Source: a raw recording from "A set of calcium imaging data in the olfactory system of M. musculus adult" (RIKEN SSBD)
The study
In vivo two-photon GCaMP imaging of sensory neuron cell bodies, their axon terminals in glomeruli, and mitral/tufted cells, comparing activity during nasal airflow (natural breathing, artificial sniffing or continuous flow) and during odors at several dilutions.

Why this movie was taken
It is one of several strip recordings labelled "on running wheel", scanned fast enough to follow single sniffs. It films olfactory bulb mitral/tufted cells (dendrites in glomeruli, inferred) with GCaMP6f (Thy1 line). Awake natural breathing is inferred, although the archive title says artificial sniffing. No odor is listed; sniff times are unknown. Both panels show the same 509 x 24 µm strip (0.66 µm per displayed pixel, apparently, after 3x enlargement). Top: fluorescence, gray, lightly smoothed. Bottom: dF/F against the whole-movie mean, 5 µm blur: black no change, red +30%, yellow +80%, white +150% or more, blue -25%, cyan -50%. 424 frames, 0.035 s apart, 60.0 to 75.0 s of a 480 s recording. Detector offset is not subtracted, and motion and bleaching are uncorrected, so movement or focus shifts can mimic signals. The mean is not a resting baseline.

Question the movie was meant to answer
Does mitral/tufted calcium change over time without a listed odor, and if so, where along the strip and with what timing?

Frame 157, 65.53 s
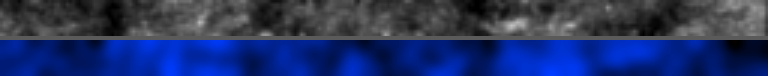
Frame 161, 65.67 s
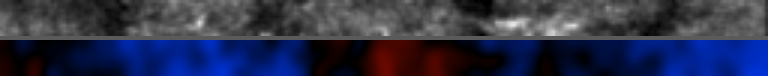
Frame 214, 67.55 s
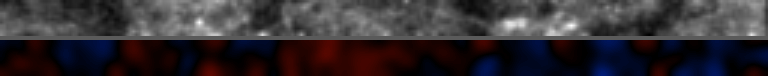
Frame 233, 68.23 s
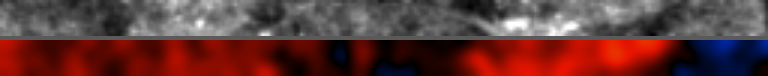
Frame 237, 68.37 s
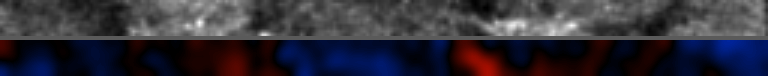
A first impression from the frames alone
One probable glomerulus fires an almost solitary odor-free calcium burst. Seen: by my notes the middle tissue goes from near its mean at 67.27 s to about 25% above it at 67.38 s, while the other domains stay within about 5% of theirs. A weak remnant is still visible at 67.55 s. Established: tufts in one glomerulus share one receptor's sensory input, and odor-free airflow can drive mitral/tufted cells. Inference: a shared breath or strip-wide focus shift should involve the neighbours, so a local source is needed. Candidates are a trace of ambient or self-generated odor, a spontaneous burst of the external tufted/mitral network, or brief release from local inhibition. The half-fall in about 0.1 s is at the fast edge for GCaMP6f, so this event tests both circuit and indicator kinetics.

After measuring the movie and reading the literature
One glomerulus briefly amplifies a shared breathing-like beat
Without any listed odor, one patch of the mouse smell centre, probably one glomerulus, brightens by about a quarter for under a fifth of a second on a single beat of a rhythm that its neighbours share at ordinary size, and one-patch rises like this occur in all four movies checked.

The tests that would decide the cause could not be run: there is no breathing trace, no filtered air, no second colour, and only 15 of 480 s. What follows concerns one event in one territory of one movie unless a count says otherwise.

The olfactory bulb is tiled by glomeruli, each collecting the axons of one receptor type and passing the signal to its own mitral and tufted cells. This strip, from a mouse inferred to be awake on a wheel with no listed odor, crosses about five such territories. The first reader picked a short flash in the middle one and called it almost solitary.

The flash is real. The middle territory rises from 2% to 26% above its mean in about 0.1 s, peaks at 67.38 s and is mostly gone by 67.55 s; the bright neighbours stay within about 5%. It covers 93 um, with edges that recur in its other rises. Three-pixel slips explain at most 6%, blur at most 1%, and bright and dim pixels scale alike. Image sharpness was low then, so a small focus change is not fully excluded.

The flash is not rare as a kind. Private rises make up 5 of 10 rises in this territory against 4.2 expected if the traces merely overlap by chance. They number 11 of 35, 5 of 32, 6 of 46 and 11 of 26 in the four movies, never above chance.

Nor are the neighbours silent. A beat of about 5.6 per second runs through the strip, within the awake sniffing range. Across four movies, rises in 18 of 19 territories lock to the beat of the others. In the cycle of the flash the neighbours rose by an ordinary amount, ranking 47 of 80, while the middle territory gave its largest of 80, 0.235 against a median of 0.060. The reader's view that a shared breath should involve neighbours is thus half right: they take part, at normal size.

Against this reading, the timing of one flash proves little. It falls on the usual upstroke, but a random moment would be as near 17% of the time. The runner-up cycle is almost as large once neighbours are subtracted (0.190 against 0.203). Some of the ripple may be motion. An airflow-independent burst therefore remains open. The decay time depends on the baseline assumed, so the event does not test the indicator.

My reading, at about 0.6, is one glomerulus responding strongly on one ordinary sniff. Why is untested. Nearest in print is PMC3610170, with small sniff responses in all glomeruli and a larger one in the glomerulus that an odor drives; PMC8059884 shows odor-free transients in a single glomerulus. Only the one-cycle example is left as new.

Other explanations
1. A trace of ambient or self-generated odor taken in on one sniff: a subcase of the best explanation, fits a one-unit, one-cycle event. PMC6597857 discusses metabolic odors driving basal activity; PMC13116878 found a small ambient contribution. Untested here. About 0.2.
2. Spontaneous external-tufted/mitral burst independent of airflow: fits locality and evenness, and neighbours showing an ordinary cycle; the event's phase alone cannot reject it (chance 17%). Against it, M's rises in general are locked to the shared rhythm (37 rises, R 0.68, null 95% 0.27). About 0.25.
3. Brief release from inhibition: no dip of M below baseline just before (0.02-0.08 at 67.20-67.30 s), but a dip is not required. Untestable. About 0.1.
4. A stronger sniff reaching all glomeruli: against, neighbours' rise ranks 47 of 80 cycles. Under 0.05.
5. Lateral motion or focus: shifts up to 3 px explain at most 6%, blur at most 1%, brightening multiplicative, neighbours flat. Low sharpness and lack of a second channel leave a local axial change at about 0.05.
6. Noise: over 10 frame-noise SD, smooth over 8 frames. Under 0.01.
7. Indicator anomaly: decay compatible with GCaMP6f (established knowledge) and baseline-dependent. No new kinetics needed.
Rivals 1 and 3 overlap with the best explanation, so the figures do not sum to one.

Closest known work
NEAREST: PMC3610170 (opened): awake mice, GCaMP2 in mitral/tufted cells; each sniff gives a small response in all glomeruli in clean air and odor adds a larger one in the cognate glomerulus; rapid sniffing raises fluorescence in clean air. Same: shared sniff signal plus glomerulus-specific extra. Differs: the extra is odor-evoked, and the indicator is slower.
PMC8059884 (opened): spontaneous transients in a single glomerulus without odorant in both glutamate and calcium sensors. Same: odor-free glomerular transients. Differs: no comparison with neighbours on the same cycle in the passages read.
PMC7378796 (opened): GCaMP6f, OSN and mitral/tufted activity locked to sniffing without odor. Differs: averages, no single outsized cycles in the passages read.
PMC13116878 (opened): awake basal activity is glomerulus-specific, driven by airflow, OSN firing and cholinergic input, fluctuating at about 8 Hz sampling. Differs: mainly a static map.
PMC6597857 (opened): 9.5% of superficial tufted cells respond to clean-air inhalation. Differs: single artificial inhalations rather than awake breathing.
PMC6175855 (opened): optogenetic single glomerulus; not a match.
LEFT AS NEW: only the one-cycle illustration, 0.235 against a median of 0.060 with neighbours at an ordinary size.

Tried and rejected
Could not be run: breathing or wheel alignment, filtered air, second channel, the remaining 465 s. Rejected: motion and image shifts, with an injected-shift control, blur, duplicate frames, a stronger common sniff. Rarity: observed private rises do not exceed the shift expectation in M (5 versus 4.2) or in any movie in total. Measurements against my reading: event phase not diagnostic alone; low sharpness; decay depends on baseline, 0.13 or 0.33 s; M residual peak only 3.3 residual SD after neighbour regression; weak phase clustering of broad private peaks (R 0.37, n 59); x shift correlates with the ripple at -0.5, though its SD is 0.04 px; dark gap columns also carry some ripple, about 3-5% versus 5-9% in bright columns.
EXCERPT AND PROCESSING: the movie is 15 of 480 s, so rarity cannot be judged beyond it. There is no time averaging or projection, so the rise was not made by either. The mean-based baseline shifts levels but not a within-domain rise; the 5 um blur cannot spread signal over 93 um; contrast changes its size (25% or 49%), not its presence, which both panels show.

